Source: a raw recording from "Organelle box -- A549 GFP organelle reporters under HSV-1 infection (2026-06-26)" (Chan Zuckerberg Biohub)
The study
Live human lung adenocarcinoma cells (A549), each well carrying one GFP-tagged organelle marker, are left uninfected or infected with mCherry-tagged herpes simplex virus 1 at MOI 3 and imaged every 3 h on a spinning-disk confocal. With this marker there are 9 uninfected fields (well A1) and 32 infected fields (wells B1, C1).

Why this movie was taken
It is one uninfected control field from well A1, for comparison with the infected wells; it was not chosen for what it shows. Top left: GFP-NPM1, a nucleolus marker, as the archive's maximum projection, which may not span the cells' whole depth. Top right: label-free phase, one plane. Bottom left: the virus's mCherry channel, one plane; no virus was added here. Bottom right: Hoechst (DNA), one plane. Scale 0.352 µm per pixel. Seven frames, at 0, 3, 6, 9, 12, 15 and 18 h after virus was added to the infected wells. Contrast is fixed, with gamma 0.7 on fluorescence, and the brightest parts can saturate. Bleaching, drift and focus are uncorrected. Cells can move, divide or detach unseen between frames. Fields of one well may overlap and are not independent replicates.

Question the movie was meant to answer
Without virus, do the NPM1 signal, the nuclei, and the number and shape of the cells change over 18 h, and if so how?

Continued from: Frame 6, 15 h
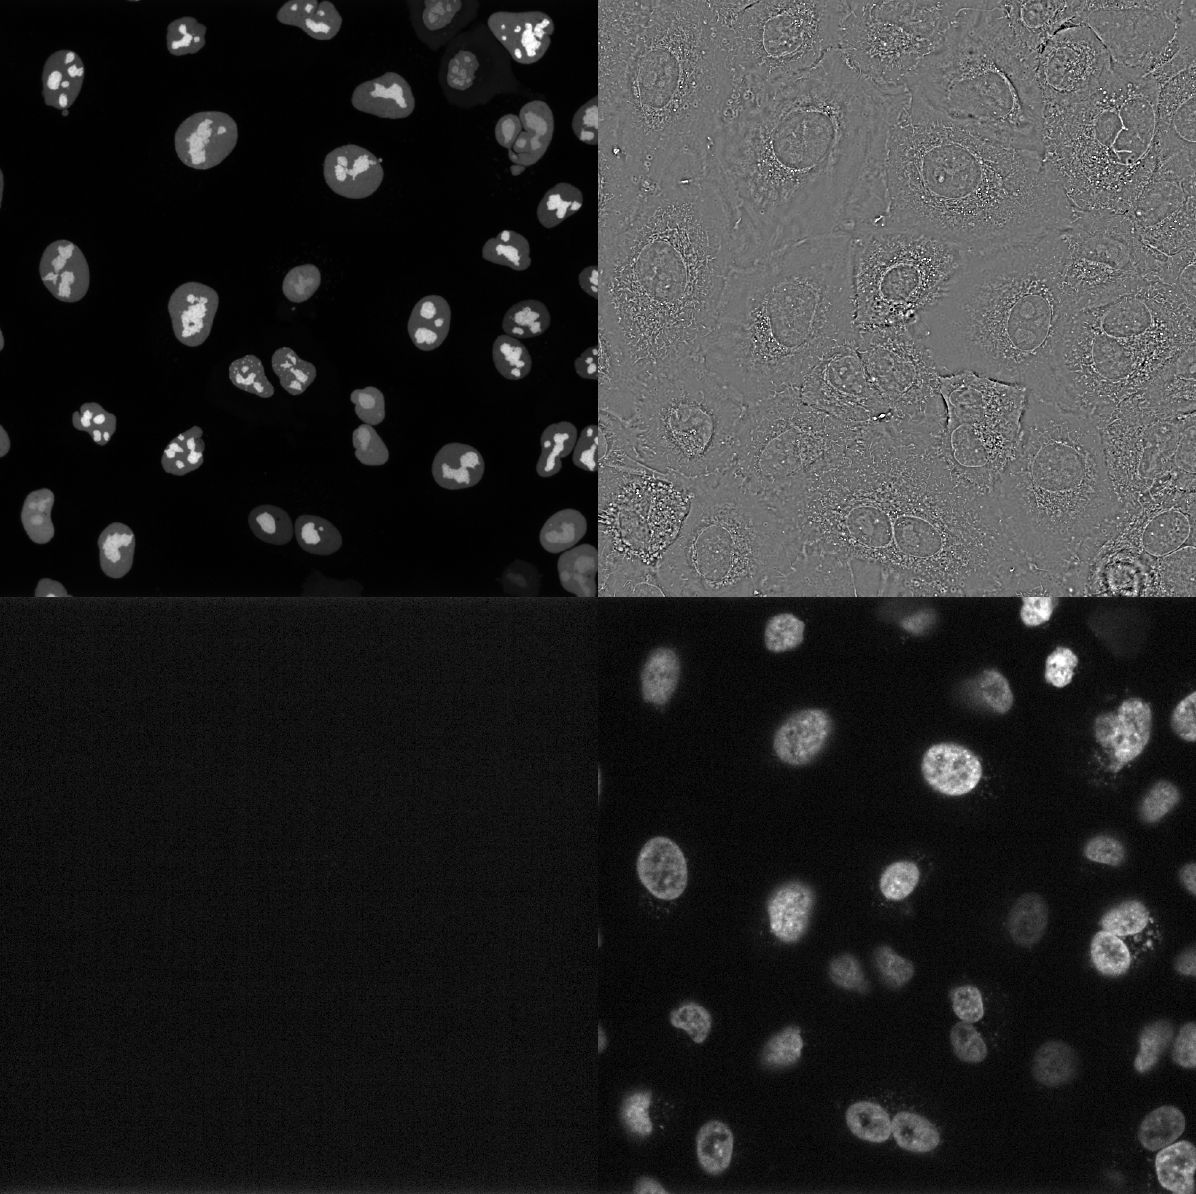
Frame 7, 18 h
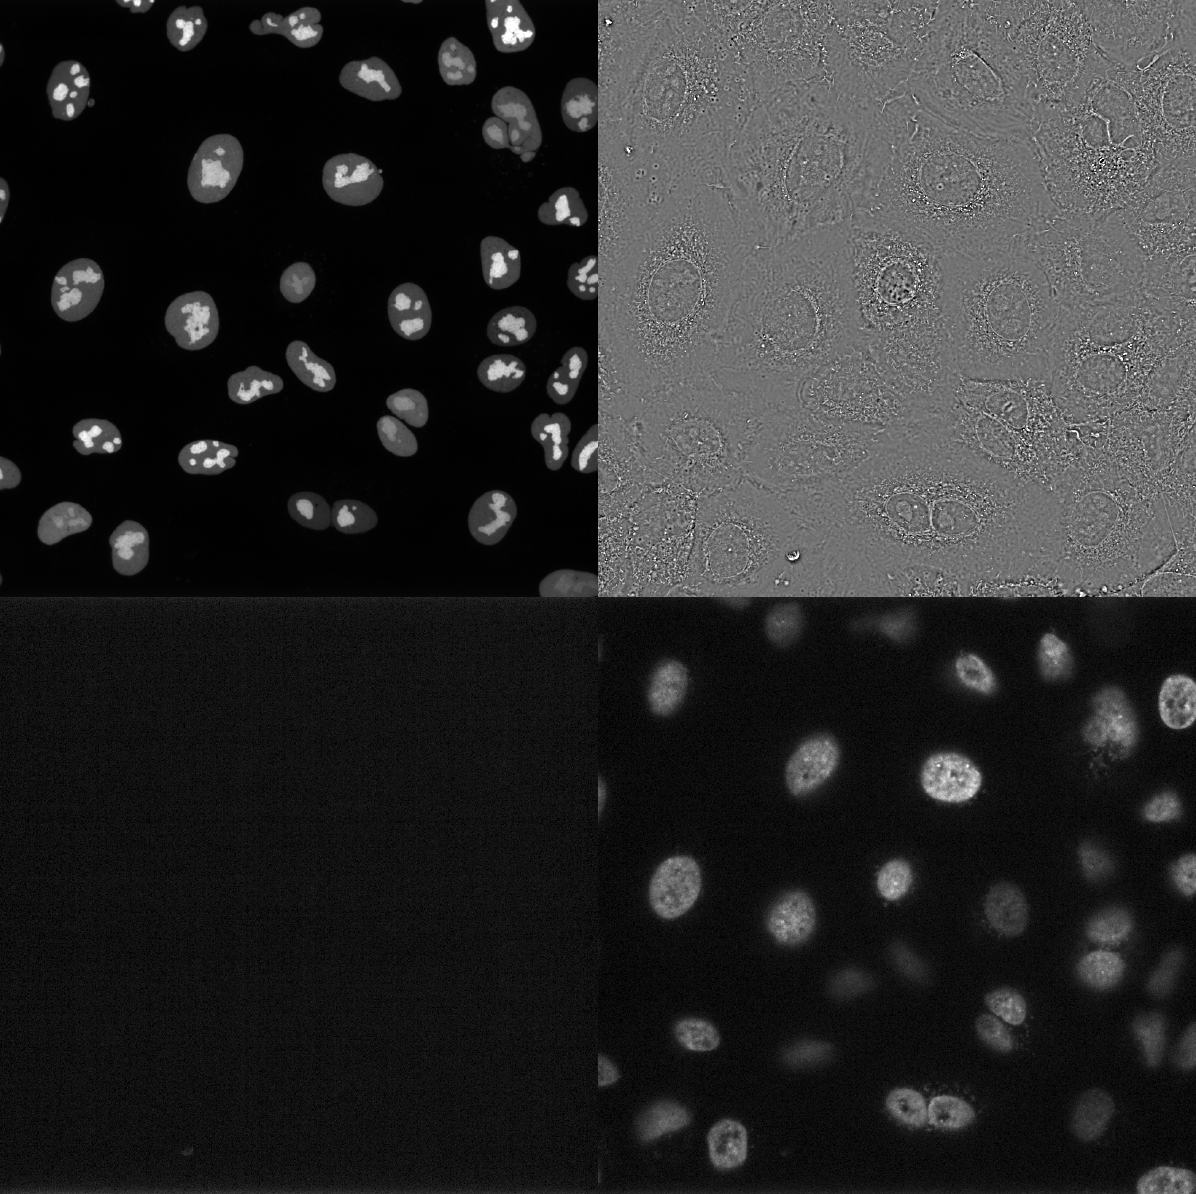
The untreated cells are mostly back in interphase, and the newest daughters are consolidating their nucleoli. In the central pair, the many NPM1 specks of 15 h have become one lobed, connected body per nucleus, and the faint cytoplasmic NPM1 has cleared. This supports early-G1 reimport and fusion. The lower-left daughters, born earlier, still hold several separate nucleoli, so the number is not a simple clock of time since division. One upper-right daughter has also cleared its cytoplasm; its presumed sister is not identifiable. The low-NPM1 daughters stay adjacent, with nuclei about 15% larger in area than at 12 h.

No mitotic figure is visible. The round cell at lower right is gone, its fate unresolved. A nucleus at the top has become lobed, probably from squeezing or abnormal division. Fainter Hoechst in several nuclei is probably focus.

Over 18 h without virus, cells closed the gap and divided, while interphase nucleoli and both nuclear pairs persisted. The only clear death was already under way at 0 h. The single faint mCherry speck coincides with debris that also shows weakly in the other fluorescence channels, so it is not evidence of infection.

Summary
Nucleophosmin concentrates in nucleoli while they make ribosomes, a known dependence on rRNA synthesis, and disperses when mitosis dismantles them. In these untreated A549 cells, it therefore reports both nucleolar form and passage through division.

From 0 to 6 h the cells mainly spread and migrated, shrinking the gap from about 17% to 1% of the field; it was all but sealed by 9 h. Interphase cells kept compact, lobed nucleoli as their nuclei moved, turned and often broadened. A cell that was dying or dead at 0 h shrank to a round DNA remnant by 6 h and was not visible at 9 h, but similar debris lay beside a central nucleus at 12 and 15 h.

Cells cut by the edges at 3 and 6 h, with NPM1 through their cytoplasm, were probably dividing. Division became obvious at 12 h, with a metaphase cell whose NPM1 was diffuse and late-mitotic daughters with cytoplasmic NPM1 specks. By 15 h those daughters had nuclear NPM1 in several nucleoli, and a new central pair, probably sisters, had many small ones. By 18 h that pair's nucleoli had merged into connected bodies, consistent with NPM1 reimport and nucleolar joining in early G1. Most cells were again in interphase.

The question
Partly answered. Without virus, NPM1 stayed in compact nucleoli in interphase cells throughout; dispersal and speckling were transient and fit division. The typical ratio of nucleolar to nucleoplasmic NPM1 was 4.8 at 0 h and 4.5 at 18 h; in one infected field it fell from 2.8 to 1.4. Nucleoli in several cells dimmed by up to 40%. In the left-hand nucleus NPM1 summed over the projection barely changed as the nucleus widened, which fits flattening. A nucleus of constant area also lost about a quarter of its signal, so bleaching or focus contributes, and protein loss cannot be read.

Six nuclei tracked from 0 to 18 h enlarged 1.3- to 1.7-fold, while new daughters had small ones. Cells became flatter and nearly confluent by 9 h. Visible nuclei, including those cut by edges, rose from about 29 at 0 h to 32 at 9 h and nearly 40 at 15 and 18 h. Division contributed, but traffic across the edges prevents a growth rate. Three other fields of this well also closed their gaps, gained nuclei and kept similar NPM1 ratios, but fields of one well are not independent replicates.

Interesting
1. Nuclear growth differs between cells. A tracked left-hand nucleus grew about 1.7-fold in projected area from 0 to 18 h (189 to 321 µm²), while a small, low-NPM1 central nucleus stayed near 140 µm². The first may be progressing through the cycle and flattening, the second arrested. The size difference is fairly sure, its cause is not. FUCCI reporters, EdU and nuclear volumes would test this.

2. Sister nuclei rebuild nucleoli by different routes. The central pair had connected bodies within 3 h of its speckled stage, while the older lower-left pair kept several. Chromosome arrangement or rRNA synthesis may limit joining; other work argues that multi-chromosome nucleoli arise from association of acrocentric short arms rather than fusion as such (PMC13726607). Confidence is moderate, because birth times are uncertain. Imaging every few minutes in 3D, with and without Pol I inhibition, would test this.

3. Two apparently binucleate cells, at lower left and near the right edge, persisted without visible division, and a multilobed nucleus at the upper right has small satellite bodies. Failed cytokinesis and missegregation could explain them. Persistence is fairly sure, origin is a guess. Fine DNA specks are not evidence of missegregation: they also lie beside many ordinary nuclei, and could be mitochondrial DNA or mycoplasma. Lamin, membrane and centromere labels, mitochondrial co-staining and a mycoplasma test would help.

